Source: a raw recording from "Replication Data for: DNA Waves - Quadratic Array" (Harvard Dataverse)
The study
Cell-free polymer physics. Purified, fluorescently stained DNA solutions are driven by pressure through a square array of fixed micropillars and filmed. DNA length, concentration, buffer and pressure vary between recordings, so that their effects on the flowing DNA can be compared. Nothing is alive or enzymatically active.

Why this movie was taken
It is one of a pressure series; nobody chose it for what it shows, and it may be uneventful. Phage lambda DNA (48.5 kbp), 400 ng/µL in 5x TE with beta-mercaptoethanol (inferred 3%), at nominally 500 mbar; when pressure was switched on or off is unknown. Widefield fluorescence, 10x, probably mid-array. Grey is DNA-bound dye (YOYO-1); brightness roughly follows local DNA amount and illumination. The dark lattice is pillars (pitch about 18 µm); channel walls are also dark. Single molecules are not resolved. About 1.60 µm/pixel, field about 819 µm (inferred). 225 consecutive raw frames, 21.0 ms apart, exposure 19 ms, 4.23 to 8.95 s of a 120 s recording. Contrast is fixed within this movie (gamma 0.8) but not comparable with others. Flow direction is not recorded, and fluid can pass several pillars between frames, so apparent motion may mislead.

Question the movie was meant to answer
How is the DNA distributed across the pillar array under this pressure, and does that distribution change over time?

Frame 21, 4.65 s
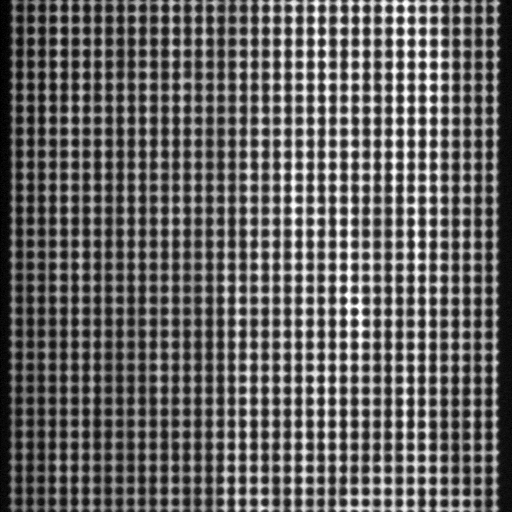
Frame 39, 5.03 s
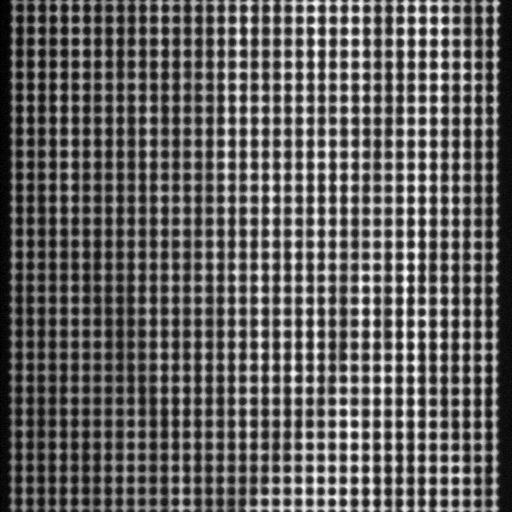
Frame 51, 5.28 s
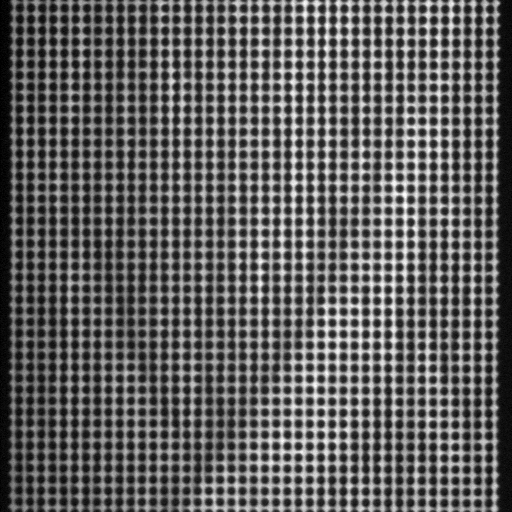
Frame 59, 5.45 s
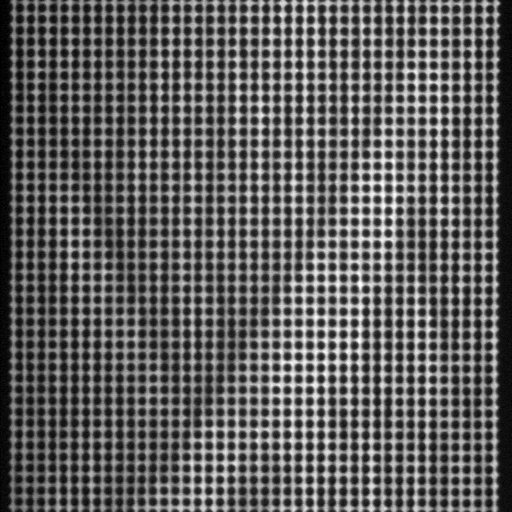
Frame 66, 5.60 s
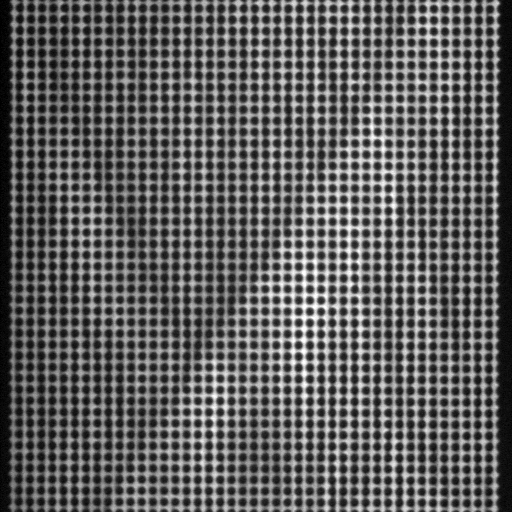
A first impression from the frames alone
DNA organises into long oblique bands of both slants that climb the array, mainly by refilling the spaces between successive pillars. Seen: from about 4.55 s, fronts tens of pillars long climb at about 0.25 to 1 mm/s. Both slants occur, forming a V, an X and an arrowhead at 5.3 to 6.3 s, then bands slanting only toward the nearer wall at 8.3 to 8.95 s. The close-ups show signal filling between successive pillars inside bands and dark gaps outside them. Established: related arrays show depleted vortices and mirrored concentration waves, so the class of event is probably known. Inference: elastic stress couples many unit cells so that they refill together. This directly answers the movie's question.

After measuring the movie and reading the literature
Slanted DNA waves pass through pillar array
When DNA solution is pushed fast through a forest of tiny pillars, slanted bands of brighter, probably denser, DNA sweep along the channel and brighten the normally dim spaces between one pillar and the next proportionally more than the open lanes; the same laboratory has already reported these waves.

What could not be tested comes first: there is no DNA-free dye movie, no tracer beads, no stress or polarisation signal and no full 120 s recording. The cause of the bands is therefore inferred throughout.

What is seen. Each lattice cell was divided into the pocket between successive pillars, the throat between neighbouring pillars, the open interstice and the pillar. Pocket maps sharpen the faint shading into lines: a V, an X and an arrowhead between about 5.3 and 6.9 s, then a single slant at the end. All 10 tracked band segments at 500 mbar climb the image, as do 6 of 6 at 400 and 27 of 27 at 750; none is found at 100 or 150. Fronts advance at 0.43-0.71 mm/s along the channel, within the reader's range. One band is already there in the first frame, and the two arms of the V are equally strong, so the reader's start time and right-hand emphasis need correcting.

Where the DNA signal changes is less clear-cut than claimed. Choosing bands by pocket brightness gives +37% in pockets and +10% in throats, but that choice favours pockets. Choosing by throat brightness gives +28% and +18%, with almost equal grey rises of 25 and 23; at 400 mbar the throat grey rise is the larger. Pockets thus change more in proportion to their low starting level, but lanes brighten too.

Could processing have made this? The main movie is consecutive raw frames, without projection or frame averaging; bands last about 18 frames at a cell, so the 19 ms exposure does not create them. Optical blur mixes neighbouring compartments. The excerpt shows 4.7 s, so recurrence is unknown and rare bands at low pressure could be missed. Averaging of frame pairs applies only to the 100 mbar movie and is too short to hide bands.

Interpretation. Flow is probably up-image, so the bands probably run downstream; their speed relative to the fluid is not established, because two measures of lane speed disagree. Elastic coupling of dead zones fits, and is what PMC10893274, the nearest paper opened, proposes for the same DNA, buffer and array type. It and PMC10603618 attribute the mirrored waves to the source paper, which I could not open. Nothing beyond a compartment measurement is left as new.

A faint pocket ripple with apparent upstream phase at 400 and 500 mbar is a lead only: a row-shuffle control matches the 500 mbar count, and the other three movies do not support it.

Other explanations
(1) Advection of dense patches from upstream. For: throat and pocket grey rises are nearly equal when bands are selected on throats, and the slow throat pattern moves with the bands. Against: two mirrored slants that cross, larger percentage change in pockets, and fast streaks outrunning the bands (value uncertain). About 0.05 as the sole cause; not excluded as a contributor.
(2) Aliasing of fast motion: bands last about 18 frames at a cell and are followed through consecutive frames. Under 0.01.
(3) Flicker, moire, focus or pillar bending: lattice stable to about 0.3 px, pillar-centre rise only 2.8 grey versus 32 in pockets, both slants, absent at low pressure. Under 0.01.
(4) Optical blur at 10x sharing signal between throat and pocket: certainly present; limits how exactly the compartments can be separated, but does not make a moving band.
(5) DNA extension or dye brightness rather than amount: not separable here; about 0.2 as contributor.

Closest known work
Nearest, opened: PMC10893274. 400 ug/mL lambda DNA in 5x TE, quadratic arrays of about the same size, diamond pattern of device-scale waves, DNA-poor gaps between successive pillars, accumulation and shedding, proposed synchronisation. Same phenomenon. Left as new here: only a per-compartment measurement (pocket versus throat) in raw movies at 10x.
PMC10603618 (opened): triangular pillars select one slant; vortices vanish and DNA accumulates abruptly as a wave passes. Same kind, other pillars.
PMC9611613 (passages opened): waves in DNA sorting arrays.
PMC6368571 (passages opened): elastic waves between two obstacles, from velocity; no array.
Qin et al. (not opened; cited in PMC10893274): elastic wave travelling upstream from a cylinder; only a lead.

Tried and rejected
Pocket dominance by temporal CV: not specific, because 1654 of 1806 cells show it at 100 mbar too. Pocket-based band mask: biased; throat-based mask added. The 100 mbar '+33% and +30%' and '6 deg slant' values from a check used a spatially smoothed baseline and mostly reflect fixed lane brightness; with a per-cell baseline the throat-selected rises are +6.5% and +7.9%, so the former are withdrawn. Lane-speed ratio withdrawn. Whole-field pocket correlation stuck near zero lag at 400 and 500 mbar. Segment speeds in a check are centroid displacements limited by the field and are not used as front speeds. Ripple: row-shuffle control weakens it. Source doi lookup failed. Searches for upstream waves in pillar arrays found nothing closer.

